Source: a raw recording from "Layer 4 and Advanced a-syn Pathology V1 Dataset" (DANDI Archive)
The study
Alpha-synuclein preformed fibrils, which seed Lewy-like aggregates, were injected into mouse primary visual cortex (V1), and neuronal calcium was imaged there in vivo to follow activity in layer 4 (3-6 months after injection) and, in other mice, at an advanced stage of pathology.

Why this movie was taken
It is one of many runs, collected across mice and months. It shows live Scnn1a-Cre:GCaMP8s mouse 1389, 4 months after injection; the file does not say whether it got fibrils or was a control. Two-photon imaging in V1 of GCaMP8s, targeted mainly to layer 4 excitatory neurons; it brightens when they fire and does not label aggregates. The run is labelled DG, read as drifting gratings; stimulus times are not stored. Left: fluorescence, fixed contrast. Right: same field, dF/F against each pixel's 30th percentile in this clip, 0% black to +112% white; fine speckle is noise and embossed edges are tissue motion. The clip is 59.6 s, 150 frames, from raw frames 540-1139 of 1500 at 10 Hz, 4 averaged per frame, so brief events are blurred. Frames were rigidly aligned and smoothed. Scale is not recorded; the picture may be rotated or mirrored. It was not chosen for its content and may be uneventful.

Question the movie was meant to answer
Which labelled neurons change their calcium signal during the visual stimulation run, when, and how are any changes distributed across the field and over time?

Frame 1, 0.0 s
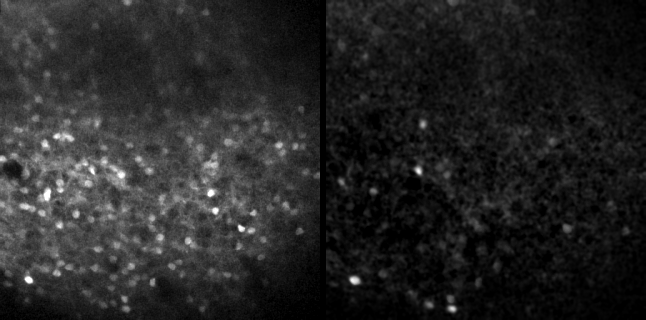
These are mainly excitatory neurons of layer 4 in mouse V1, the main cortical target of visual input relayed by the thalamus. They pass that input on to one another and to the upper layers. When a cell fires, calcium enters through voltage-gated channels, binds GCaMP8s and brightens it; pumps and exchangers then clear the calcium, so the signal fades more slowly than the spikes that caused it. Drifting gratings, known to drive V1 cells selectively by orientation and direction, probe whether this input stage still responds in tissue where alpha-synuclein fibrils may have seeded aggregates; this mouse's group is unknown.

At this moment activity is sparse. Labelled somata are packed across the lower two-thirds of the field, but only a handful stand well above their own baselines: one near the lower left corner, one in the left-central group and a small cluster at the lower edge. Several somata that are bright in raw fluorescence barely register in dF/F, so their brightness probably reflects high expression or sustained calcium. The dim upper region may be a vessel's shadow or tissue with fewer labelled cells, and the round dark gap at the left edge is probably a vessel. Whether a grating is on is unknown.

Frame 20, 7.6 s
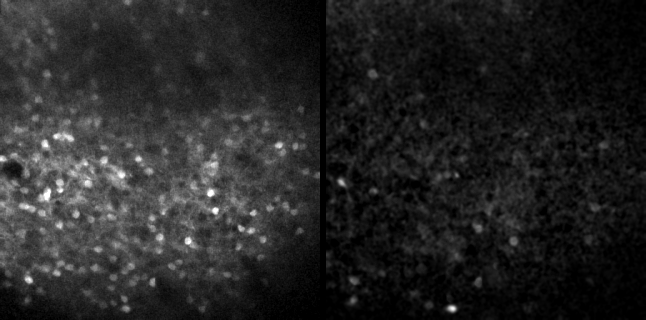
Different layer 4 cells fire in turn, mostly in short bouts, rather than the population responding together. The bright left-central soma is almost back to baseline by 1.2 s, while the cell beside the presumed vessel peaks and a few mid-field somata light up. A small group near the lower left follows at about 4 s, then one soma there flares at 5.2 s and has faded by 6.4 s. The vessel-side cell is up again at 7.6 s, so it has fired in at least two bouts. The soma at the lower edge stays raised throughout; GCaMP8s signals usually decay within about a second, so it probably keeps spiking.

The diffuse signal between somata, probably neuropil, also rises and falls, with low points near 2.4 and 6.4 s. This could reflect shared input from gratings or arousal, but the drops reach even the sparsely labelled upper region, so slight focus or intensity changes may contribute. Without stimulus times, orientation tuning and spontaneous firing cannot be separated.

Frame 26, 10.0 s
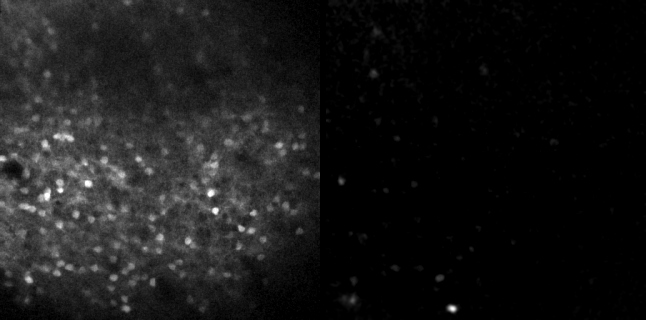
Layer 4 goes through another shared rise and fall, with individual cells firing on top of it at different moments. The diffuse neuropil signal, probably calcium in the many fine processes between somata, strengthens to about 8.4-8.8 s, then collapses to near or below baseline by 10.0 s. This follows the low points near 2.4 and 6.4 s, so a cycle of roughly 4 s is possible. Gratings switching on and off could produce it, as could slow cortical state changes. The densely labelled tissue darkens while faint speckle persists at upper left, which argues against a uniform intensity change, though a focus shift remains possible.

One mid-field soma peaks at 8.4 s, two left-central neighbours are up at about 8.8-9.6 s, and a lower cell flares at 9.2 s; all have faded by 10.0 s. This staggering could reflect different tuning or spontaneous firing. The lower-edge soma stays bright through the collapse, supporting sustained firing of its own.

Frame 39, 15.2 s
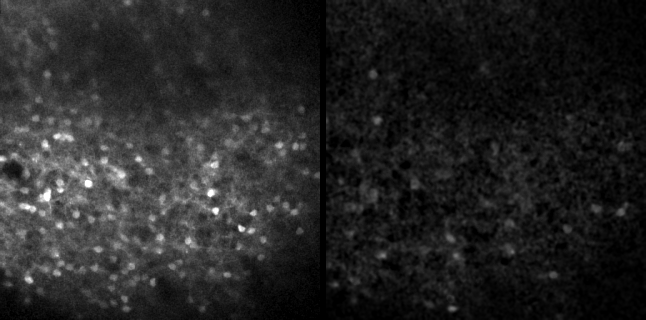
Layer 4's diffuse signal rises and falls once more, and a scattered set of cells fires together within that rise. The neuropil begins to recover at 10.8 s, slips back to about baseline at 11.2 s, then stays raised from 11.6 to about 13.2 s. It collapses at 13.6 s, is silent through 14.4 s and is fully back by 15.2 s, which strengthens the case for a cycle of about 4 s. The false start at 11.2 s shows the drive is not a smooth wave. Some somata stay dark against the raised neuropil at 15.2 s, so a uniform intensity change is unlikely, though focus shifts are not excluded.

At 12.8-13.2 s a mid-field soma flares to about double its baseline, alongside two toward the right and a left-central pair. They outlast the neuropil and fade by 14.4 s, as residual calcium or brief extra firing would allow. They may share a grating preference; in mouse V1, similarly tuned cells are typically scattered. Two lower mid-field somata rise at 11.6-12.8 s and again at 15.2 s, suggesting repeated recruitment by the shared input.

The lower-edge soma dims stepwise after 11.6 s, so its long bout is finite and its firing probably tapers.

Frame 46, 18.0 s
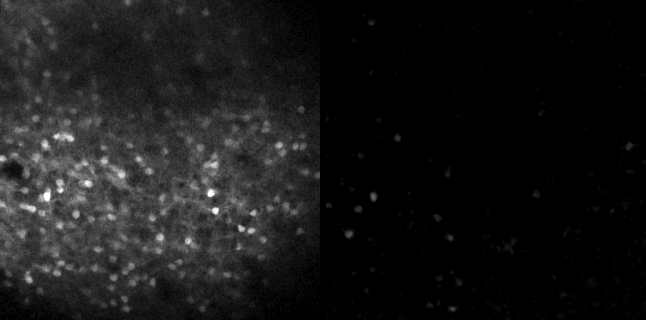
Layer 4 completes another shared rise and fall, and its cells join at different points within it. The neuropil stays raised through 17.2 s, then drops sharply by 17.6 s and lies below baseline at 18.0 s, again about 4 s after the previous collapse. That regularity favours a timed drive such as gratings over irregular arousal changes. This time the drop also silences the sparsely labelled upper region. Stimulus light reaching the detector is unlikely to be the main cause, because the signal falls in proportion to how brightly each area is labelled, whereas stray light should add about the same amount everywhere. The upper region probably shares the change through its own labelled processes or out-of-focus fluorescence; a brief focus change is not excluded.

Individual somata do not simply follow the drop. A left-central cell and a second cell beside the presumed vessel rise by 16.0 s, while a lower-left pair brightens only at 16.8-17.2 s, one peaking at 17.2-17.6 s as the neuropil collapses. Most remain faintly detectable at 18.0 s, consistent with residual calcium after firing. The late onsets could reflect delayed recruitment, a particular grating phase or spontaneous spikes.

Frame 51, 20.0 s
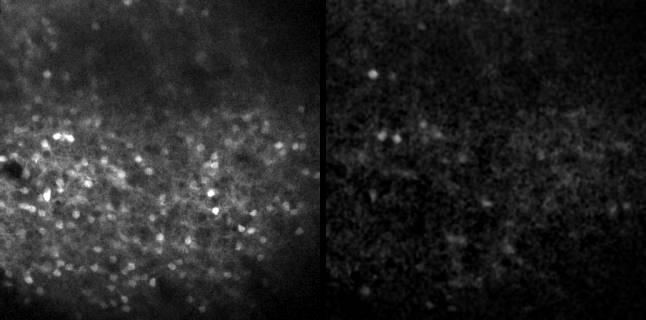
Layer 4 begins another shared rise from its lowest point so far, at 18.4 s, when only a few somata keep fading residual calcium. The trough again falls about 4 s after the last. The recovery is uneven: neuropil in the upper and middle field brightens at 18.8-19.2 s while the lower field stays dark, filling in only by about 20.0 s. A uniform light or intensity change should lift everything together, so this weakens that explanation for the rise. Input reaching neighbouring parts of the visual map at different times could produce it, but a focus shift or tissue tilt could too.

A different set of cells is now recruited. An isolated soma in the sparse upper region is lit from 18.8 s and stays bright to 20.0 s, suggesting continued firing. A soma toward the upper right peaks near 19.2 s and fades, a briefer bout. One left-central cell rises by 19.2 s and its neighbour joins at 20.0 s. The change of active cells between cycles would fit a new grating direction, but one cycle cannot show tuning.

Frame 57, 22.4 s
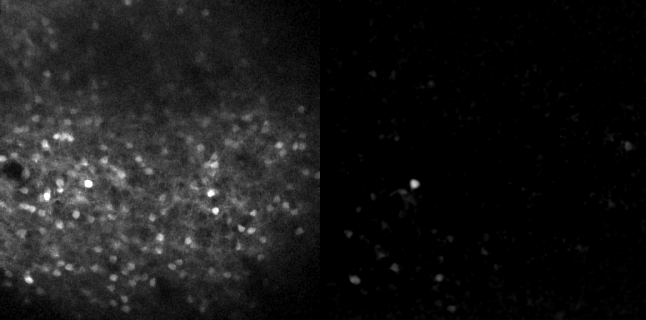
Layer 4's shared activity ends in an orderly way, dying out first in the upper and right field and last in the lower. The neuropil is broadly raised at 20.4 s, shrinks to a band across the lower field by 21.2 s, and is nearly gone by 22.0-22.4 s, again about 4 s after the last trough. Since the rise also reached the lower field late, activity seems to pass across the tissue. A moving grating edge crossing the visual map could do this, as could a travelling cortical wave. Uniform stimulus light leakage could not, though tissue tilt remains possible.

Cells hand over too: the isolated upper soma and left-central pair fade after 20.4 s. Another left-central soma, one of the two neighbours briefly active near 9 s, switches on at 20.8 s, peaks at 21.6 s at about double its baseline and stays bright through the trough, so it probably keeps firing. Faint strands beside it brighten as well, perhaps its dendrites. A lower soma joins at 21.2 s, and a lower-left one at 22.0 s, after most neuropil has fallen silent.

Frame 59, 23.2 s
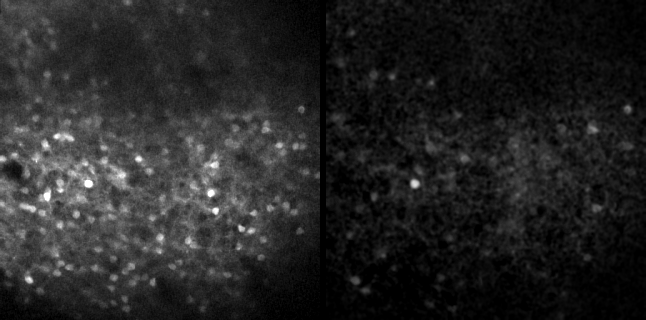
Layer 4 starts a new shared rise, and the tissue re-engages in the same order as last time. Neuropil is near baseline at 22.4 s, stirs faintly in the upper and right field at 22.8 s, and by 23.2 s is raised through the middle field, most clearly in a patch right of centre, while the lower field lags. If gratings change direction between cycles, an edge sweeping the visual map should not keep this order, so the repeat weakens that idea. A fixed difference in input timing across the tissue, a recurring cortical wave or repeated tilt fits better, though two cycles are few.

The bright left-central soma stays lit from one cycle into the next, so its firing probably spans the trough, but the strands beside it have faded. Several lower somata fade, consistent with calcium clearance, while a soma at the right edge and one toward the upper right brighten by 23.2 s, probably recruited by the new rise.

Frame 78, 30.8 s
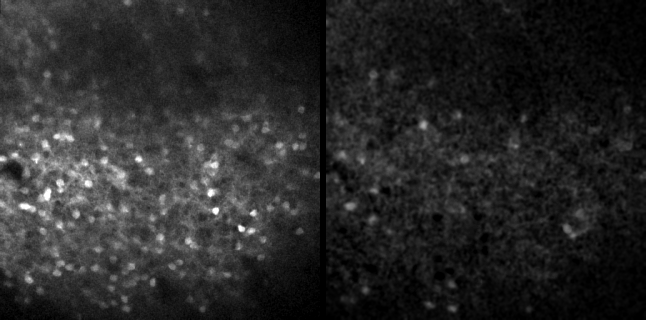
Layer 4 runs through two more shared rises and starts a third, while individual cells take up different places in the cycle. The neuropil peaks at 24.4 and 27.6-28.0 s, dips at 25.6-26.0 and 29.6-30.4 s, and is broadly up again by 30.8 s, so the roughly 4 s rhythm persists. These dips are shallow and stay just above baseline, unlike earlier troughs, so some drive continues between rises. The lower middle field still lags at 27.2 s, but at 25.6 s it is already dark while the left field stays raised. My earlier idea of a fixed order therefore holds better for recovery than for decline.

The isolated upper-left soma follows the shared signal, bright at 24.4 and 28.4 s and weak at both lows. A lower-right soma runs later: it switches on at 24.4-24.8 s, at the crest of the rise, stays strong through the 25.6 s low, sags by 28.4 s and fires again from 28.8 s through the next low. It may respond late in the stimulus, to a particular grating phase or to stimulus offset. The mid-field soma that flared near 13 s does so again at 28.8-29.2 s, once more as the shared signal wanes. A group below the presumed vessel brightens from 25.6 s and outlasts the next low, suggesting continued firing. The left-central soma has dropped to about a third of its peak by 25.6 s, so its long bout is ending.

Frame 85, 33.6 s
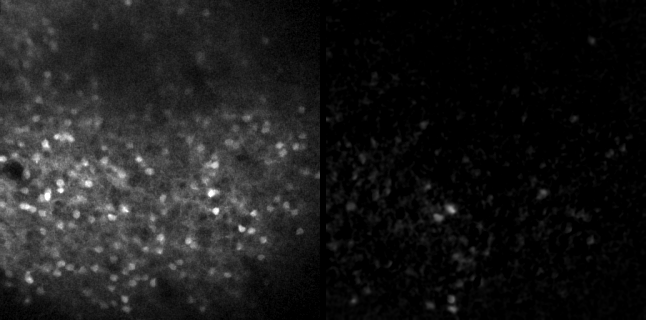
Layer 4 goes through its strongest shared rise so far and falls back at 33.6 s, 4 s after the start of the last low. Neuropil is broadly raised from 30.8 to about 33.2 s, peaking near 20-25% above baseline in the middle field at 31.6 s. The lower field rises together with the rest but less strongly, with some somata staying dark, so any delay there is small this time. As the signal declines, the upper field quiets first, while a lower mid-field patch and several somata there brighten by 33.2 s. This resembles the decline near 21 s, but not the one at 25.6 s, so the route varies. Local circuits may respond later here, or prefer a different grating phase.

Two neighbouring mid-field cells show the clearest staggered recruitment: one rises at 31.6 s, the other is bright by 32.8 s, and both remain elevated at 33.2 s, dimming but visible at 33.6 s. Shared late input or mutual excitation could link them. Upper-field somata, including the isolated upper-left cell, have already faded, consistent with an earlier place in the cycle.

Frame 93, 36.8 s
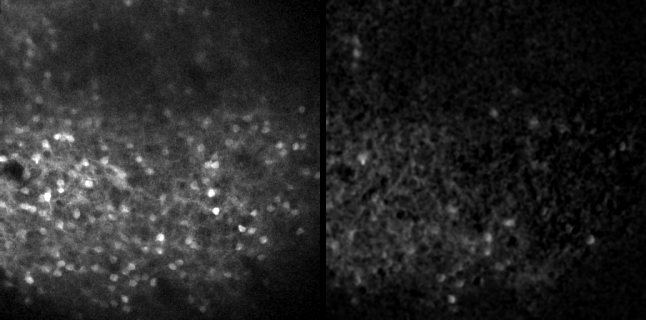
Layer 4 stays quiet for unusually long, then re-engages abruptly. Neuropil sinks further from 34.0 s to about 10% below baseline at 35.2-35.6 s, where the roughly 4 s rhythm predicted an earlier rise, and is broadly raised by 36.4 s. A weak or delayed response to one stimulus could explain this, as could a lapse in arousal or cortical state. The sparse upper region also goes dark, so a slight focus change may deepen the trough.

Of the two neighbouring mid-field cells, one nearly fades by 34.8 s, while the other stays faintly raised through 35.6 s, too long for residual calcium alone, so it probably keeps firing at a low rate.

At 35.6 s the first faint signals return in the lower middle field, so my earlier view that recovery reaches the lower field last is not a fixed rule. A lower mid-field soma and one in the sparse upper-left region, not the isolated cell that followed earlier rises, stand out at 36.4 s. By 36.8 s the lower one is dimming and a cell beside the presumed vessel has brightened, the one that rose at 16.0 s. Neuropil is then strongest in the left and lower field.

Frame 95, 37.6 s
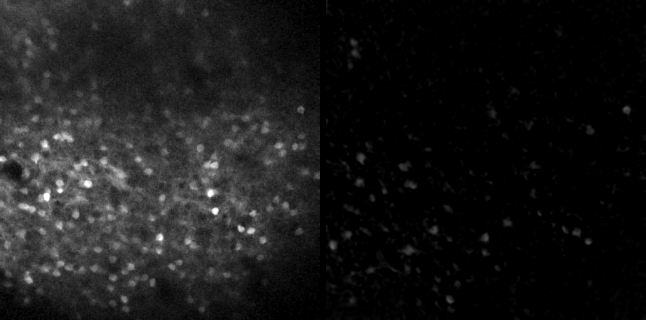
Layer 4's late response is cut short, and its end falls back on the earlier schedule. Neuropil shrinks toward the left and lower field by 37.2 s and collapses by 37.6 s, 4 s after the drop at 33.6 s, although the rise began late. A self-sustaining rhythm should probably have shifted after such a delay. The on-time ending fits an external timer such as the grating schedule better, with a weak or late response inside one cycle. This is a single case, and a small sideways tissue shift coincides with the collapse.

Somata across the left and lower field stay faintly raised through the collapse, including the same cell beside the presumed vessel and two left-central cells that emerged at about 37.2 s. Residual calcium can explain most of these. One lower-left soma shows short strands on either side, which could be calcium in proximal dendrites or an edge left by the shift. A soma near the right edge becomes clear only at 37.6 s, so it probably fires as the shared signal ends.

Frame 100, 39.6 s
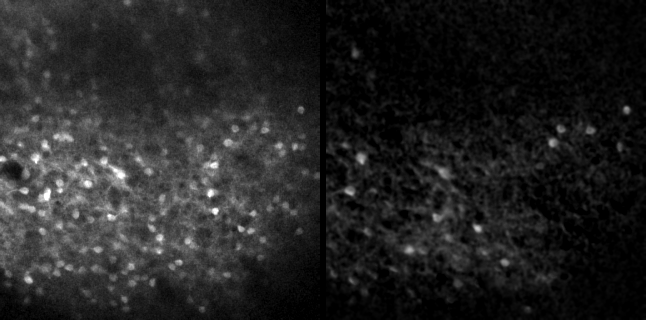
Layer 4 re-engages promptly, but this time the shared rise is modest, only about 6% above baseline, and individual cells dominate it. After its low point at 38.0 s, neuropil stirs by 38.4 s and keeps rising to 39.6 s, so the earlier delay did not carry over into this cycle. That fits a drive timed from outside, with one weak or late response in the cycle before. The lower and left field recovers early while the lower right stays dark, again contradicting a fixed recovery order.

A lower mid-field soma leads: faint at 38.4 s, bright at 38.8-39.2 s and dimming at 39.6 s while its surroundings still rise, consistent with a short early burst. It is the cell that flared near 13 and 29 s as the shared signal waned; now it fires at the start of the rise, so its place in the cycle is not fixed. Others join later, including two cells near the presumed vessel, a cluster toward the upper right and a left-central soma with an adjoining strand, perhaps a dendrite, though slight tissue motion now streaks the signal. The soma near the right edge, which had faded after 37.6 s, brightens again, so it is not tied only to the shared signal's end. Different input timing or tuning could stagger these cells; spontaneous firing remains possible.

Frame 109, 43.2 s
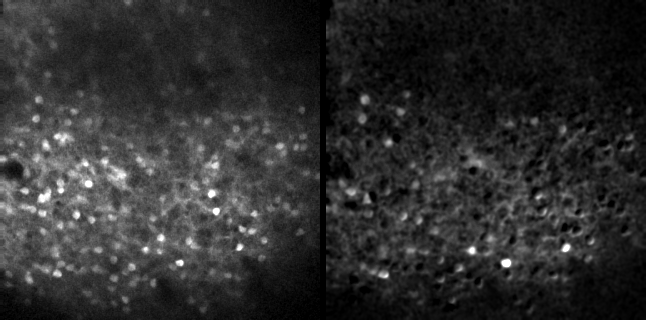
Layer 4's roughly 4 s rhythm weakens as tissue movement grows. Neuropil dips partly at 40.0 s, well before the predicted trough, then climbs in the left and lower field while the upper field lags. Where a trough was due, at about 42 s, there is only a shallow dip at 42.0-42.8 s, deepest in the upper field, before a broad rise at 43.2 s. Small shifts already present since about 37 s become strong, with embossed, dark-edged somata spreading by 43.2 s, so the mouse probably shifted or ran. In other studies, running changes visual responses of layer 4 excitatory cells much as in layer 2/3 (PMC5030095), and arousal could mask the cycle here, but displacement also distorts dF/F. The external timer is therefore hard to test in this stretch.

The clearest firing passes between cells that also brighten in raw fluorescence. As the cell beside the presumed vessel fades after 40.8 s, the left-central soma of the long bout near 21-25 s fires again, peaking at 41.6 s and declining through 42.4 s. A lower-right soma flares at 42.4 s, with a short strand that may be a dendrite, and two lower mid-field somata jump to about double their baseline at 43.2 s. The upper-left somata that emerge alongside the motion are less certain, since a focus shift could reveal them.

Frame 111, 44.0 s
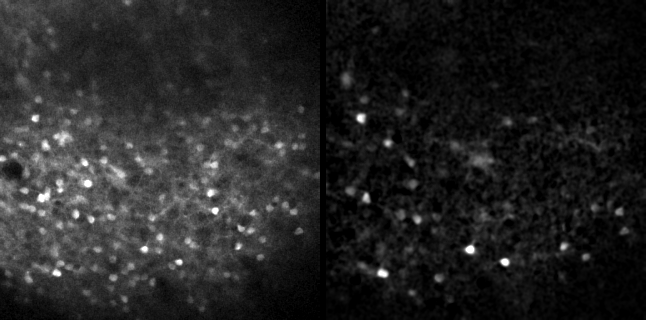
Layer 4 holds a newly recruited set of cells active while its shared signal weakens. Neuropil roughly halves from 43.2 to 44.0 s but stays above baseline, so this is not a full trough. The embossing clears at the same time, so some of the loss is probably tissue settling. The number of clearly raised somata barely changes, which separates these cells from the shared rise.

Several of them were nearly silent before the movement. The two lower mid-field somata stay at about double their baseline, one strengthening as its surroundings quiet, which points to continued spiking. A lower-left soma also strengthens, while the lower-right cell dims as calcium clears. One upper-left soma brightens in raw fluorescence by 43.6 s and stays bright after the embossing has gone. These cells were already visible as faint somata before the movement, so newly started firing is likelier than cells simply coming into focus. Arousal or running could have recruited them, but neither was recorded here.

Somata at the right edge emerge, and faint strands, perhaps dendrites or axons, appear at 43.6 s. Together with a persistent blurred mid-field patch, they suggest a slightly different depth is in view, so not every newly visible structure need be newly active.

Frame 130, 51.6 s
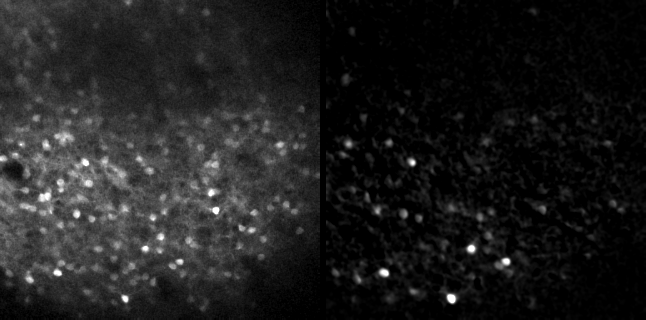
Layer 4 returns to its roughly 4 s rhythm while a set of about a dozen cells stays active across cycles. Neuropil is raised at 44.4-45.2 s, collapses by 46.0 s, recovers from 47.2 s and peaks in the left and lower field by 48.8-49.2 s. It then collapses abruptly at 49.6 s, bottoms at 50.0 s and only partly recovers by 51.6 s. The troughs near 46 and 50 s match the schedule before the movement, so the rhythm kept its timing through the disturbance and an external timer fits well.

The persistent cells were nearly silent before the movement. The two lower mid-field somata stay bright through both collapses, and the lower-left one dims at 46.4 s but recovers by 48.0 s. A lower-edge soma, a neighbour of the one active early on, emerges at 46.4 s and is strong from 47.6 s on; a left-central cell is raised too. Repeated spiking explains this better than residual calcium, though a lasting small depth change could add to it. Other cells are briefer: the mid-field soma that flared near 13, 29 and 39 s peaks again at 45.2 s, as the shared rise ends, alongside one near the right edge with a longer tail. A third cell near the presumed vessel switches on at 48.8 s and stays raised to 51.6 s.

The blurred mid-field patch has mostly faded by 46.4 s, but the image does not fully return to its earlier state and faint embossing persists, so the tissue remains slightly displaced.

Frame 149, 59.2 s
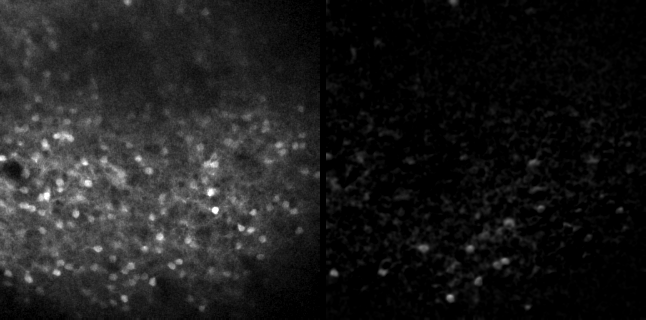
Layer 4 completes two more shared cycles while the sustained firing that outlasted the movement winds down unevenly. Neuropil is raised in the left and lower field at 52.8 s, collapses by 54.0 s to a low at 54.4 s, returns at 55.2 s, most clearly toward the right, and stays up to about 56.8 s. It then collapses by 57.6 s and is lowest at 58.4-58.8 s. The roughly 4 s spacing still favours an external timer, probably the gratings. At 54.0 s a diffuse patch beside a lower mid-field soma outlasts the collapse, probably local late activity.

That soma, with a short strand that is probably a dendrite, stays bright through the first trough, flickers afterwards and is weak by 59.2 s. The lower-left one dims in the trough, returns to full strength at 55.6-56.0 s and then declines, so it is re-driven with the cycle rather than merely clearing calcium. The lower-edge soma falls from 53 s and is weak by 57.6 s. Most of the cells recruited during the movement are no longer clearly raised by 58 s.

Meanwhile, the left-central cell active near 21 and 41 s rises at 52.8 s as its neighbour slowly fades, and a soma at the upper edge peaks at 56.0-56.4 s. The mid-field cell seen repeatedly since 13 s fires again at 56.4 s. A lower-left-corner soma peaks at 56.8-57.2 s, and the lower-left cell that flared near 5 and 17.5 s flares at 57.2 s, again as the shared signal falls. Different cells thus join each cycle and some return, but tuning cannot be assigned.

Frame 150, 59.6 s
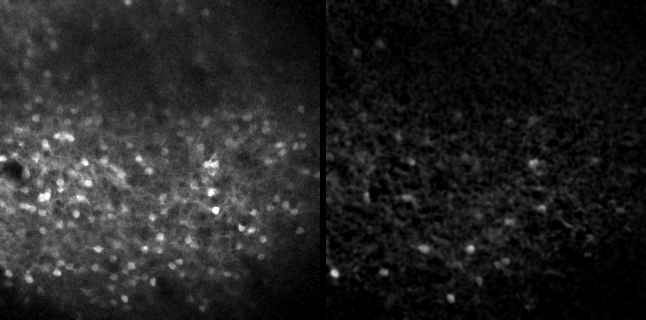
Layer 4 is starting another shared rise as the clip ends. Neuropil climbs across the whole field, from about 14% below baseline at 58.8 s to 6% above it at 59.6 s, as quick and as large as earlier recoveries and at the time the rhythm predicts. Faint dark edges show that a little displacement remains, but the view of the tissue has not changed since the preceding trough, so movement explains little of the rise.

The lower-left-corner soma and a lower mid-field one brighten where they already stood out, which suggests renewed spiking. A pair right of centre also brightens, with a strand that may be a dendrite. The diffuse lower patch beside them fades.

Over the minute, a shared signal recurred about every 4 s, while individual cells joined for brief bouts or fired across several cycles. Gratings are the likeliest timer, but neither tuning nor any effect of alpha-synuclein can be judged here.

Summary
Layer 4 excitatory neurons receive thalamic visual input and share it locally. Their spikes admit calcium, which brightens GCaMP8s until the cells clear it. Over the minute, this population combined a shared rhythm with sparse, changing activity in individual cells.

The diffuse signal between somata, probably neuropil, rose and fell with a period of about 4.0 s, with lows near 2, 6, 10, 14, 18.4, 22.4, 38, 46, 50, 54.4 and 58.6 s, shallow ones near 26 and 30 s, and a long one at 34-35.6 s. In mouse layer 2/3, neuropil responds to moving gratings and varies coherently over at least 200 µm (PMC5519560). After one late, brief response (about 36-37.2 s), the next trough came on time. Tissue movement, slight from 37 s and strong near 43 s, coincided with a weakened rhythm, but the earlier timing was back by 46 s. Four of five other gratings runs examined, two from this mouse and two from other mice, also show a component near 4 s, so an external timer, probably the gratings, is likely.

Individual cells differed. Some fired briefly; a lower-edge cell was strongly active from 0 to about 12 s; neighbouring mid-field cells outlasted the shared signal at 33.2-33.6 s. During the movement about a dozen cells that had been nearly silent switched on, and they stayed active through the trough at 46 s; several also spanned that at 50 s. Most had subsided by 58 s. The spatial order of recruitment varied, so I do not conclude that a fixed wave crosses the tissue.

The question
The movie answers this partly. It shows which cells change and when: scattered somata, mostly in the densely labelled lower two-thirds and more in the brighter left half, where changes are also easier to detect. Only a minority is clearly active at once. Different cells dominate at 0.0, 33.6, 43.2 and 59.6 s, and few remain raised in the troughs before the movement, compared with about 15 at 46 s. Neighbours sometimes fire together, but no lasting spatial cluster is evident.

It does not show that any cell responds to a grating. Stimulus times are missing. Stray stimulus light is an unlikely main cause of the shared signal, which scales with local labelling, but focus changes may contribute. Movement makes 43.2 s uncertain. Tuning and any effect of alpha-synuclein cannot be judged.

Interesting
1. The cells switched on during the movement stayed active for several seconds afterwards. Arousal or recurrent excitation might sustain their firing, or a small depth change might add to it. Examined examples were faintly visible beforehand, so confidence in real new activity is moderate; in the cause, low. Recording running speed, pupil size and a calcium-independent reference fluorophore would help separate these.

2. A few cells return in selected cycles, late in the shared rise or as it falls. One mid-field soma flared near 13, 29, 45 and 56.5 s, but once, at 39 s, early in a rise; a lower-left soma flared near 5, 17.5 and 57 s. They might prefer one grating direction, a late grating phase or stimulus offset. Confidence in the repeats is high; in the meaning, low. Aligning many trials to stimulus times, with blank trials, would test it.

3. Two somata right of centre stay bright in raw fluorescence throughout, yet change only modestly in dF/F. Their raw brightness reaches the display ceiling, so only dF/F can show change. They could express much GCaMP, fire steadily or hold raised calcium; a percentile baseline hides steady signal. Confidence in the brightness is high; in its meaning, low. Calcium-independent excitation or lifetime imaging of a suitable sensor, then staining the same cells for phosphorylated alpha-synuclein, could distinguish expression from calcium and test a link to pathology.

